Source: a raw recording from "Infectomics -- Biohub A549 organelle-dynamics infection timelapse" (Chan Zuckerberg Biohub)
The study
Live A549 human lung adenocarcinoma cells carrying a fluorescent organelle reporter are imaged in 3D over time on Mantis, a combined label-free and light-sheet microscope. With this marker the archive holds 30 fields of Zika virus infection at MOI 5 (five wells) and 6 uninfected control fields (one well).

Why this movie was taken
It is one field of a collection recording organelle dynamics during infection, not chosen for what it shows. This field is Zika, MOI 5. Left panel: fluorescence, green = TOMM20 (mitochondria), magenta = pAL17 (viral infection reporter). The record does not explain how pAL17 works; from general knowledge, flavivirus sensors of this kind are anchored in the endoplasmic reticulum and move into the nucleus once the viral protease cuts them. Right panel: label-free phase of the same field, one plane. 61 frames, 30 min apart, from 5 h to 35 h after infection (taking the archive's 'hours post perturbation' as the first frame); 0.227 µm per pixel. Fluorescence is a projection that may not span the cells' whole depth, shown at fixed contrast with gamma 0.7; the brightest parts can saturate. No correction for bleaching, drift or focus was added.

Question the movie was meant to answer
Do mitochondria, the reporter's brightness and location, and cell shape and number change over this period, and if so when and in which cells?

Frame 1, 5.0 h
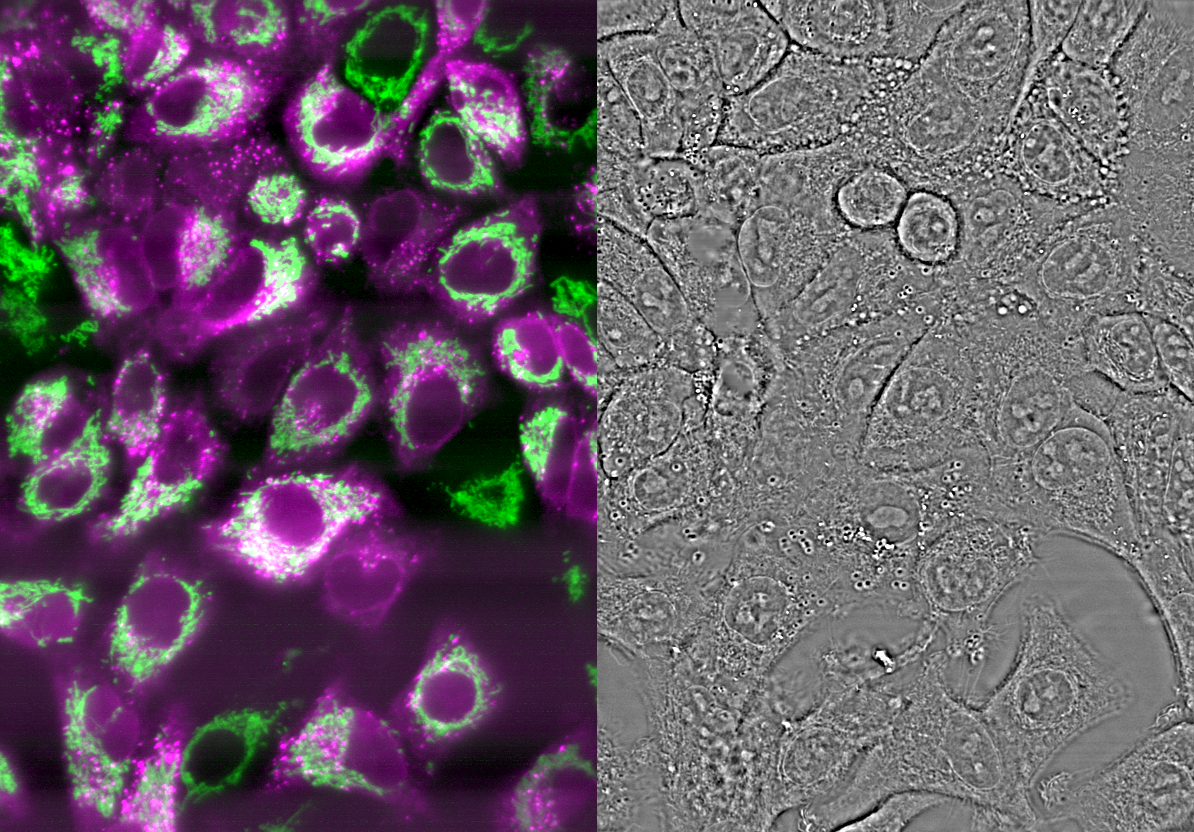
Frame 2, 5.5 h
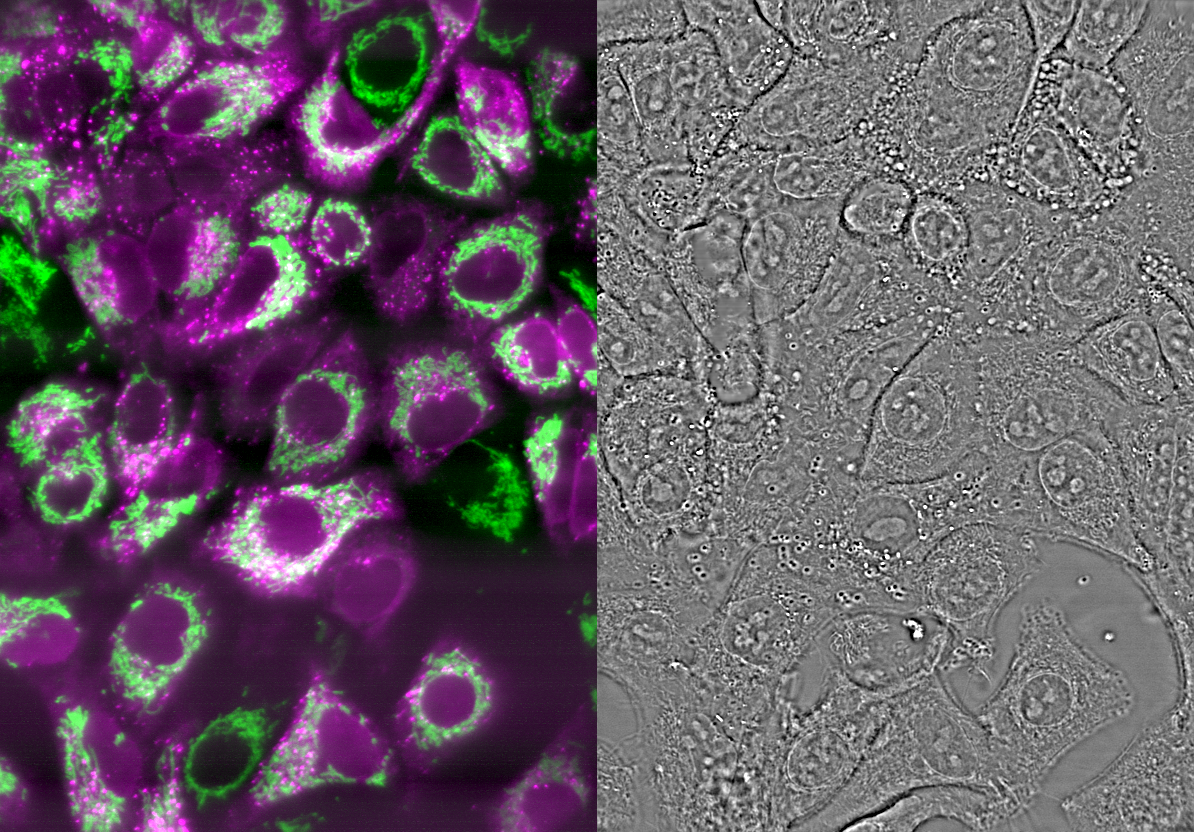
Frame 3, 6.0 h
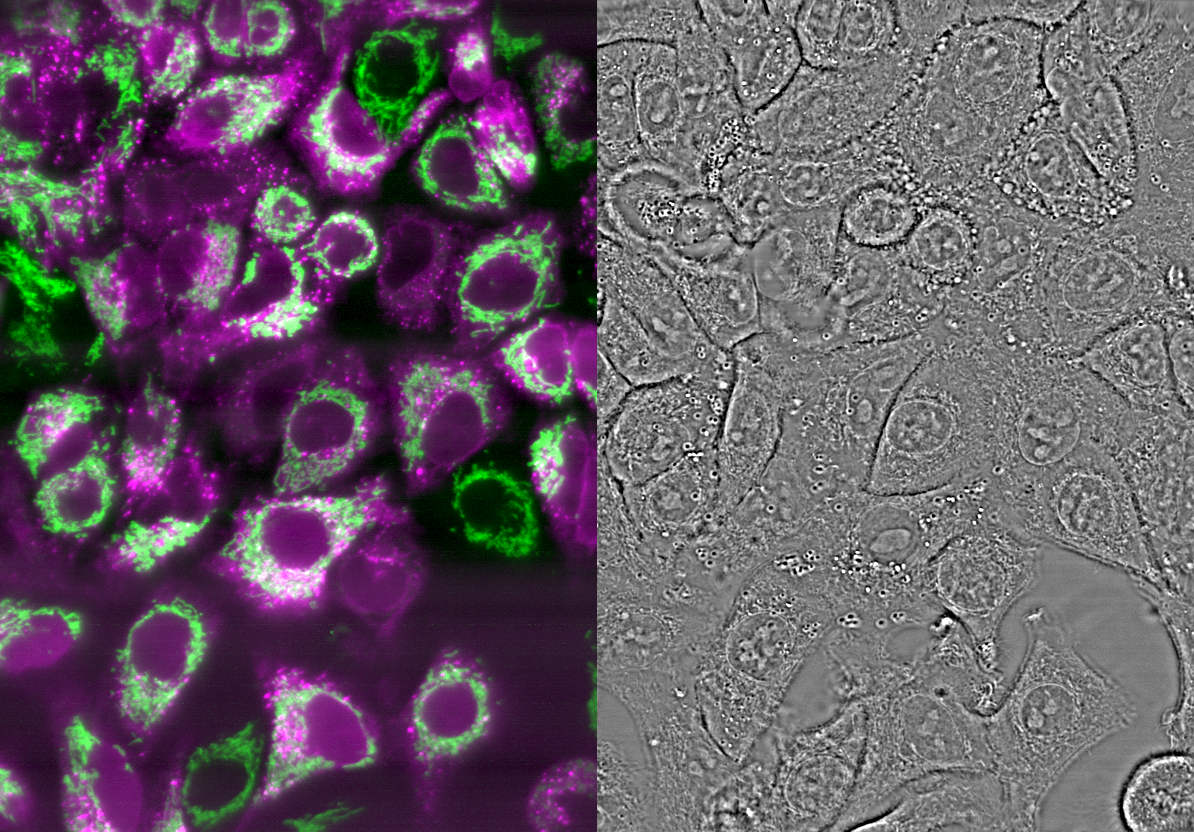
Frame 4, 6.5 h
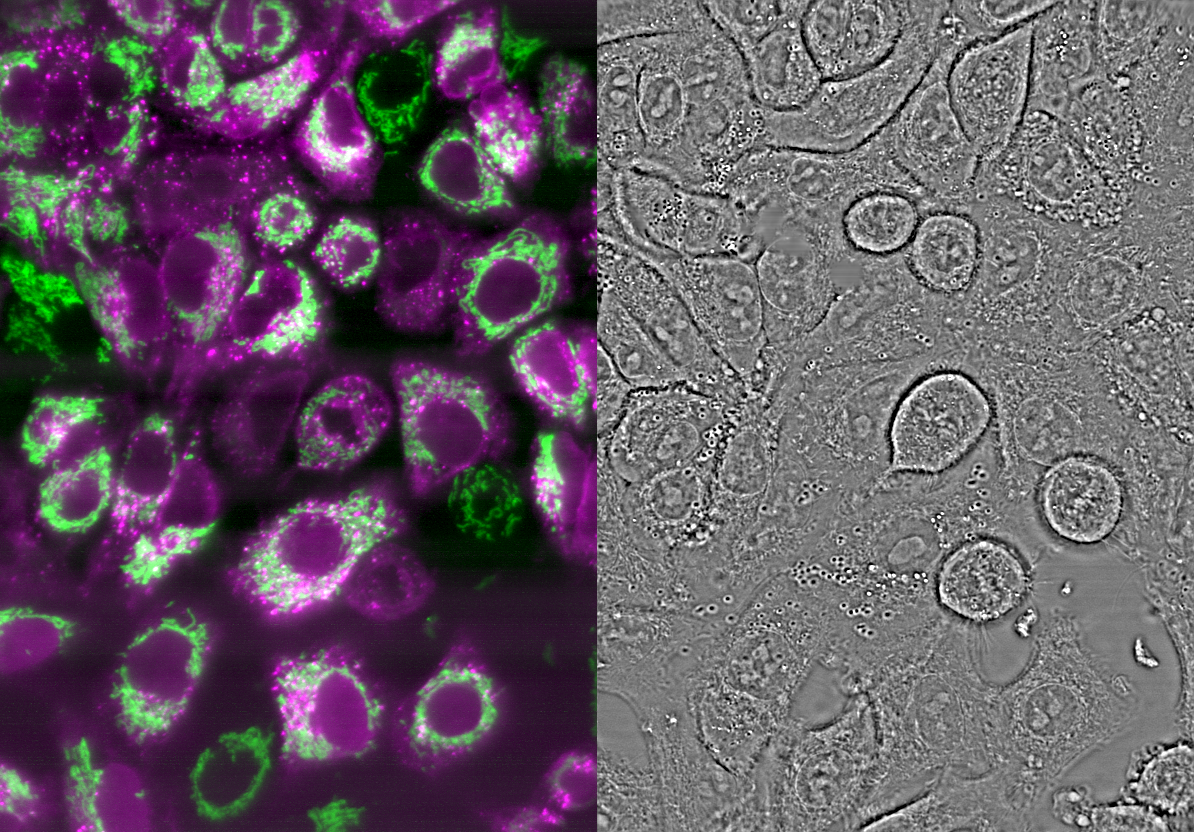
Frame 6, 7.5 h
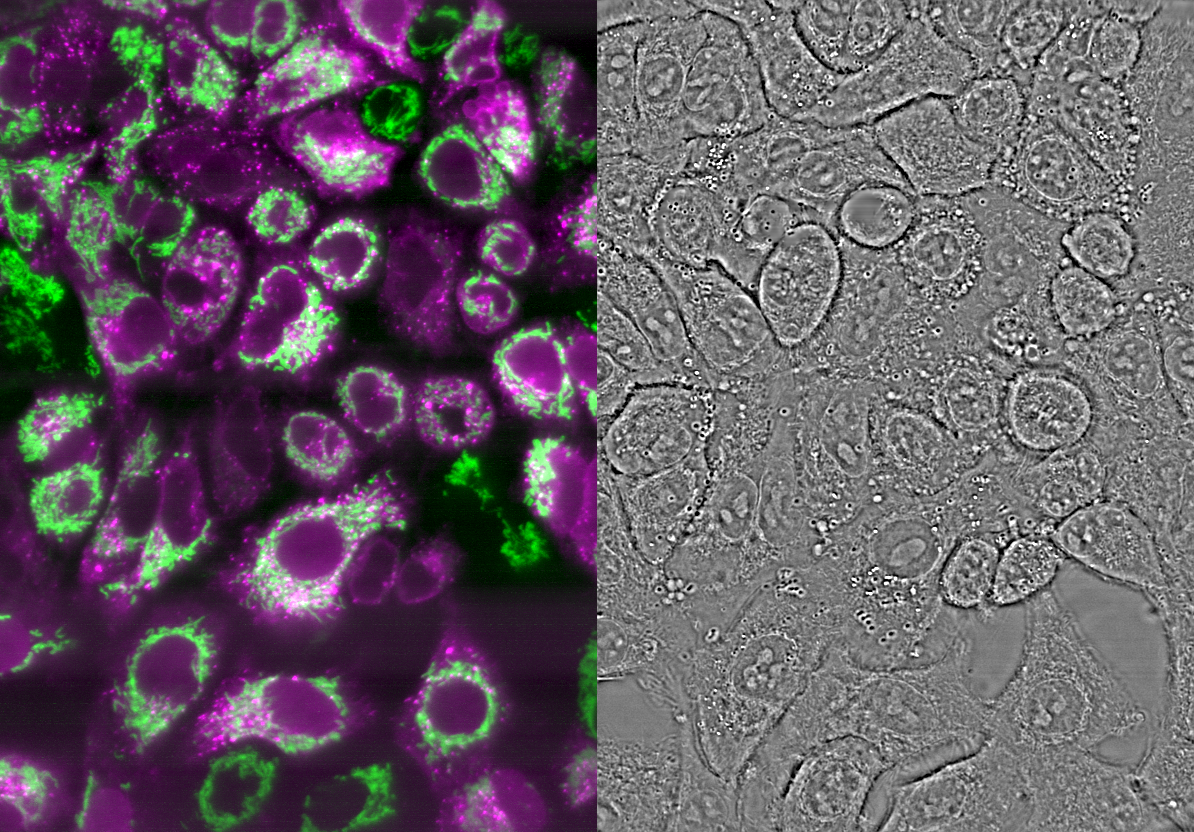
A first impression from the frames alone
Touching compact cells with opposite reporter fates: one fills its nucleus and stays round, the other respreads and gains cytoplasmic pAL17. Seen in frames: the pair can be followed throughout. From about 18.5–20 h the upper-left cell has a pAL17-filled nucleus. It stays small and round, and its TOMM20 ring thins to a partial arc by 33–35 h. The lower-right cell softens, tapers and enlarges into a well-spread ringed cell, and its cytoplasmic pAL17 becomes stronger from about 23 h. Its nucleus stays darker than its cytoplasm to 35 h. A cytoplasmic gain while the field dims cannot be bleaching. Inference: two adjacent, similarly shaped cells in the same medium differ in protease exposure, or infection holds one rounded while the other recovers. The notes treated them as an unchanging pair. Their contrast is a matched comparison inside the field.

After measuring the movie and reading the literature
Touching cells: one shows infection, the other not
Of two touching lung cells in a Zika-infected dish, one switched on the infection signal in its nucleus at about 16 hours and stayed small and round, while the other never switched by 35 hours, spread out and got brighter; switched cells beside unswitched ones are common in the infected fields and were already reported with a similar sensor.

What could not be tested comes first: no viral antigen, no 3D volume and no division is recorded, so the infection state, kinship and the cause of either cell's shape are inferences from one pair. The one test of ordinary growth as the cause of the brighter cell's gain came out against it, though weakly.

At 5 h two small rounded cells touch above the centre of this Zika-infected A549 field. Both can be followed to 35 h without an identity swap.

The upper-left cell begins with an ordinary ER pattern. Between 15 and 17 h its nuclear rim disappears, its cytoplasm empties and its nucleus brightens in absolute terms. The nucleus/cytoplasm ratio goes from about 0.6 to 1 at 16 h, 2.3 at 20 h and 2.8 at 24 h, two to three hours earlier than stated. It stays small and round; its nuclear signal then fades and its mitochondrial ring becomes a partial arc.

The lower-right cell never reverses by 35 h (ratio 0.5-0.7). It spreads from about 15 h and grows from 233 to 379 square microns between 18 and 28 h. Its cytoplasmic reporter rises while the field dims: 1.3-fold per area, 2.0-2.2-fold summed, with summed TOMM20 up 1.3-1.8-fold, then partly falls back. Bleaching, scaling and saturation cannot give this. A change of depth within the projection could contribute, because nucleus and cytoplasm brighten together. Six unswitched control cells rose at most 1.35-fold in summed reporter, so ordinary growth is not shown to suffice. Their outlines are imperfect, however, and none was a rounded cell respreading. I prefer respreading and growth at about even odds; early ER expansion in a late infection remains open.

The contrast itself is not unusual. Switched nuclei lie beside unswitched cells in 4 of 4 infected fields and, by eye, in 0 of 2 control fields from one well. A detector found 51, 28, 24 and 33 hits over five frames in infected movies (the same nuclei recur) and 1 and 3 in controls; the two control hits inspected look false. The simplest account is patchy productive infection. That infection holds the first cell rounded is not shown: both were round for about nine hours before the switch.

The archive has no paper. A Zika protease reporter in A549 cells already showed asynchronous nuclear switching, a plateau of the switched fraction, and different fates of switched and unswitched neighbours (PMC5850402). A dengue reporter showed rising ER signal, but in switching cells (PMC9640912). Only a cytoplasmic gain in one unswitched cell is left unmatched.

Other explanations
1) B is infected late or abortively and its ER expands before detectable cleavage. For: ER brightening accompanies dengue infection (PMC9640912); B exceeds the six control cells in summed pAL17, and its ring rise of 1.40 exceeds the genuine control tracks shown (at most 1.19; the 1.27 track was a gap). Against: in that paper ER signal correlates with nuclear reporter, which B lacks, and B's gain declines after 28 h. About 20%.
2) Focus or projection change as B flattens. For: nuclear and cytoplasmic signals rise together; projection may not span the cell depth. Against: sharp nuclear rim throughout, smooth 9-h rise, TOMM20 rising less than pAL17. About 20%, as a main cause.
3) Overlapping bright neighbour. Against: B's own reticular ER and rim brighten inside its outline. For: a neighbour touches it in frames 43-50. About 3%.
4) Reporter expression varies by itself (cell cycle, promoter). Not testable here; about 7%.
5) Infection holds A rounded while B recovers. Untested as a cause: both were round for about 9 h before A switched; n = 1.
6) Sisters with opposite fates: touching and similar in size at 5 h, but no division recorded; cannot tell.
7) Bleaching or display scaling: cannot give opposite trends in neighbours in the same frames.

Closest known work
Nearest: PMC5850402 (opened in passages): ZIKV-NLS-GFP protease reporter in A549 cells, live imaging at MOI 10. Nuclear translocation first seen at 8-9.5 h, none in mock; the switched fraction rises within 28 h then plateaus; more than half of switched cells die within 16 h of switching, while unswitched neighbours mostly survive. Same: cell line, virus, sensor principle, coexisting switched and unswitched neighbours. Differs: no mitochondrial marker, followed touching pair or cytoplasmic gain in the passages read.
PMC9640912 (opened in passages): FlavER in U2OS with dengue; translocation from about 8 h, half-maximal about 14 h, correlated with rising perinuclear ER signal; neither in mock. Differs: its ER gain is in translocated cells.
PMC7785723 (not opened): Zika-induced mitochondrial fragmentation in neural cells.
LEFT AS NEW: only B's cytoplasmic gain without switching, in one cell.

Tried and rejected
First automated tracker (green-ring LoG): rises up to 1.83 and one 'conversion' in controls; the crops inspected showed some of its control tracks in gaps between cells, and it missed A. Not used for rates or conversion counts.
Second tracker (dark nucleus with bright rim): retrieves B, but only 3-6 tracks per movie, some in gaps; weak comparison. It also gave another main-field cell a 1.49x rise, but that track began off the cell (0.20 to 0.23 once on it).
Outline test in controls: ran against ordinary growth as an explanation; several outlines include neighbours and B itself is lost in the last frame.
Switched-nucleus detector: misses visible switched nuclei and sometimes outlines only part of one; counts are a comparison, not fractions.
Searches on heterogeneity, sister cells and cytopathic effect gave nothing closer.

